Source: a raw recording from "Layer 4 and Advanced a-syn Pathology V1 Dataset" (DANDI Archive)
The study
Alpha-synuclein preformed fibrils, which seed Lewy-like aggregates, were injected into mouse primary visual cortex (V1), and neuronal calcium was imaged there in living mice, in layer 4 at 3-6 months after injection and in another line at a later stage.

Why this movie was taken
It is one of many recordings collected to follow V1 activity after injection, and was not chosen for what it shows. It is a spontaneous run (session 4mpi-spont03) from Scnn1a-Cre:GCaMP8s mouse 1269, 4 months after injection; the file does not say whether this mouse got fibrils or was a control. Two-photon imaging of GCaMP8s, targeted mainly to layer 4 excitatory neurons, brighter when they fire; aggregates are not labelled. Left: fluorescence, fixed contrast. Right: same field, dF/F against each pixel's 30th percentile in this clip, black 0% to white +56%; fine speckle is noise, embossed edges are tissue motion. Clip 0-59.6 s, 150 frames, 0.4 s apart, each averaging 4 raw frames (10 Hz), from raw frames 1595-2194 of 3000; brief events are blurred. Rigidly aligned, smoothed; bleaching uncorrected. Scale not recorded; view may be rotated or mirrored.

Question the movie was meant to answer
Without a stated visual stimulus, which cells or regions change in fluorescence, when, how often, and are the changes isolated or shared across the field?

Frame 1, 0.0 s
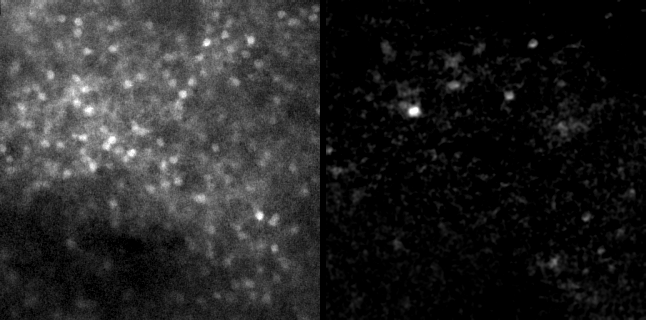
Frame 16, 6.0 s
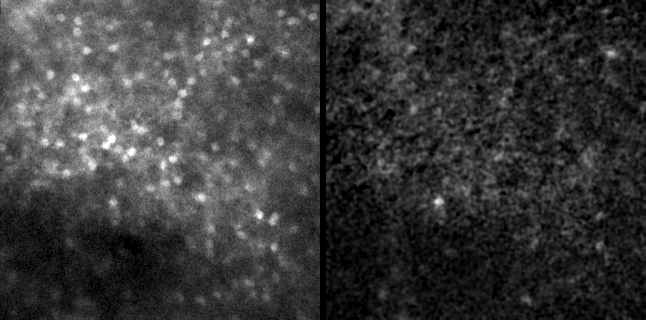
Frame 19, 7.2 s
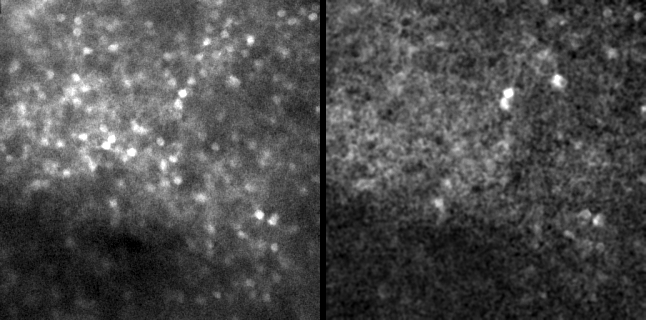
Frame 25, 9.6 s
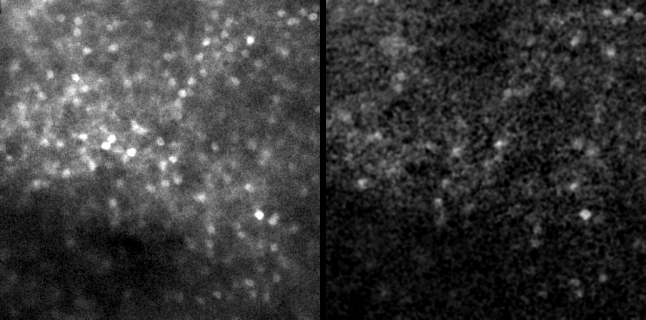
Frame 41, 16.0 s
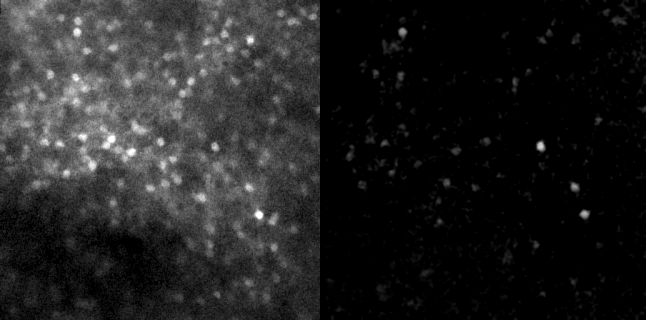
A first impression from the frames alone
The shared signal often builds gradually but collapses abruptly, and recurs at intervals often near 4 s. Seen: rises take about 0.8-1.6 s (for example to 34.8 and 56.8 s), yet large falls occur within 0.4 s (25.2 to 25.6 s, 36.8 to 37.2 s). Peaks noted near 3, 7, 11.6, 16.8, 21, 25, 30, 34.8, 39, 42.5, 51, 53 and 56.8 s are often about 4 s apart, though irregular. Established: calcium indicator signals normally rise faster than they fall, the opposite asymmetry. Inference: part of the haze may not be calcium. Candidates are axial brain motion, haemodynamic absorption, laser or detector fluctuation, or a mouse heartbeat near 10 Hz aliased by the 10 Hz frame rate. A slow arousal rhythm with sudden withdrawal of drive is also possible. Peaks were judged by eye and selected.

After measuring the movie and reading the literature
Shared glow is real; sawtooth rhythm not shown
In one minute of recording, this mouse's visual cortex brightens and dims as a whole by about 7%, but large falls are about as common and as steep as large rises and no four-second beat could be shown; the swing is not simply a lamp or detector flicker and is probably ordinary background nerve-fibre calcium signal, though that source could not be tested directly.

What could not be tested comes first: there is no z-position, behaviour, second colour or full-rate trace, so the source of the haze stays inferred.

The haze is real. Mean fluorescence on the fixed-contrast left panel has an SD of 7.5%, and 4 of 4 regions, shade included, move with it. Five of 5 other movies share such a signal.

The waveform claim is not shown. Of 25 steps above 8%, 14 are falls and 11 rises (p 0.69). Median rises and falls both last 1.2 s, 0.4 s skew is -0.08 (p 0.35) and the average peak is symmetric. The same statistic detects fast-rise transients in 89% of 56 local cells and strong injected sawtooths, though weak ones are missed about half the time. Against this, a weak 1.2 s asymmetry (-0.39, p about 0.04 uncorrected) has the same sign in both halves; mouse 1001 is opposite. Display clipping explains the impression: a 10% dimming at 25.2-25.6 s took near-black pixels from 4% to 67%.

A 4 s beat is not shown either. Seventeen intervals average 3.2 s, no more regular than surrogates (p 0.34), and neither spectrum nor autocorrelation beats red noise there. Yet 6 of 17 intervals are 4.4 s, and a jittered rhythm could hide in a one-minute clip.

The source: in 107 of 112 somata the contrast over surround follows the haze less than a common gain predicts, 81 with intervals wholly below, 1 above; differences repeat in independent halves (r 0.47). So a common gain is not the whole cause here. But texture exponents of 0.72-0.81 allow a partial gain, the dimmer movies depend on the dark level, and axial motion also makes cells differ. Few cells dim as the haze brightens (2 of 112 with intervals below zero), and template match is unrelated to haze here, though negatively related in three other movies. Lateral motion explains 3.5%, and aliased heartbeat fails because scan bands move together.

The best reading, about 70%, is shared neuropil and out-of-focus calcium as known in V1 layer 2/3 (PMC5519560). Some haze falls are faster than typical cell transients, but jGCaMP8s can decay by half in 0.2 s in a fly assay. The record has no analysis or treatment group, and no source paper was found. Nothing here bears on alpha-synuclein.

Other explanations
Laser or detector gain as the whole cause: rejected in this movie, 81 of 112 somata below and 1 above the expected gain, with repeatable differences. A partial gain component is not excluded. Main cause: about 12%.

Axial motion: not testable without z or a structural channel. Template correlation never falls below 0.943 and is unrelated to haze here (r 0.06), so a large jump is unlikely; but the same correlation is -0.29, -0.38 and -0.52 in movies 68, 1151 and 1001, which either real activity or focus change could cause. Somata with intervals wholly below 0 are only 2 of 112 (18 of 735 overall); focus shifts would be expected to dim some cells as others brighten. About 12%. Such artefacts are documented in V1 boutons (PMC7318612).

Lateral motion: 3.5% of haze variance (p 0.65), step size unrelated to speed (r -0.04). It does matter in mouse 1001 (18.5%, p below 0.01). About 1% here.

Heartbeat near 10 Hz aliased by scanning: predicts a full phase cycle along the slow scan; instead first and last bands correlate 0.88 (rows) and 0.83 (columns), one-step 0.80 and 0.76. About 1%, assuming one continuous scan per raw frame.

Haemodynamic absorption: steps of 11-16% in 0.4 s in both directions are too fast (established knowledge). About 2%.

Rhythmic arousal with sudden withdrawal of drive: the rhythm and 0.4 s asymmetry it needs are not shown; an irregular arousal-linked signal falls under the calcium reading and is untested.

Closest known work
NEAREST, PMC5519560 (opened at passages): two-photon mouse V1 layer 2/3, OGB and GCaMP6s; neuropil fluctuations coherent to at least 200 um and brain-state dependent. Same: field-wide shared neuropil signal. Differs: layer 2/3, mostly visual stimulation, no rise/fall or interval test in the passages read. Left as new: only the same kind of shared signal in Scnn1a GCaMP8s recordings, which is a minor extension, and a weak unproven 1.2 s asymmetry.
PMC9950142 (opened at passages): neuropil calcium tracks LFP in anaesthetised Thy1-GCaMP6f somatosensory cortex. Differs: area, layer, anaesthesia.
PMC8643497 (opened at passages): awake layer 2/3 S1 after striatal fibrils; raised spontaneous activity, raised correlations during whisking but not stationary epochs. Differs: neuropil subtracted, treatment known.
PMC10060165 (opened at passages): jGCaMP8 kinetics.
PMC7318612 (opened at passages): z-motion artefacts in V1.
PMC10238096 (not opened; abstract): arousal-related cholinergic and noradrenergic axon signals; lead only.

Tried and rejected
Peak/trough detection, time-reversal skew, phase-randomised and AR(1) surrogates, injected sawtooths, peak-triggered averages, additive/gain controls, per-soma bootstrap counts, dark-level check, scan-band phase, registration, display clipping. A check is discarded in full: it read a file a check had already linearised and converted intensity twice; its measurements were redone in checks. Black-fraction lines in a check were nan for the same reason and redone in a check. Minimum regional slopes near the darkest spot may be lowered by clipping (1.2% of left-panel pixels).

Could processing have made it? Black clipping in the dF/F panel exaggerates falls. Averaging 4 raw frames hides asymmetry faster than 0.4 s; the sawtooth control included that averaging with a 0.2 s fall and was still detected when strong. A 60 s excerpt holds about 14 cycles of 4 s and weak power for irregular rhythms. Rigid alignment and smoothing do not create a field-wide brightness change (inference); the mean was measured on the fixed-contrast left panel.

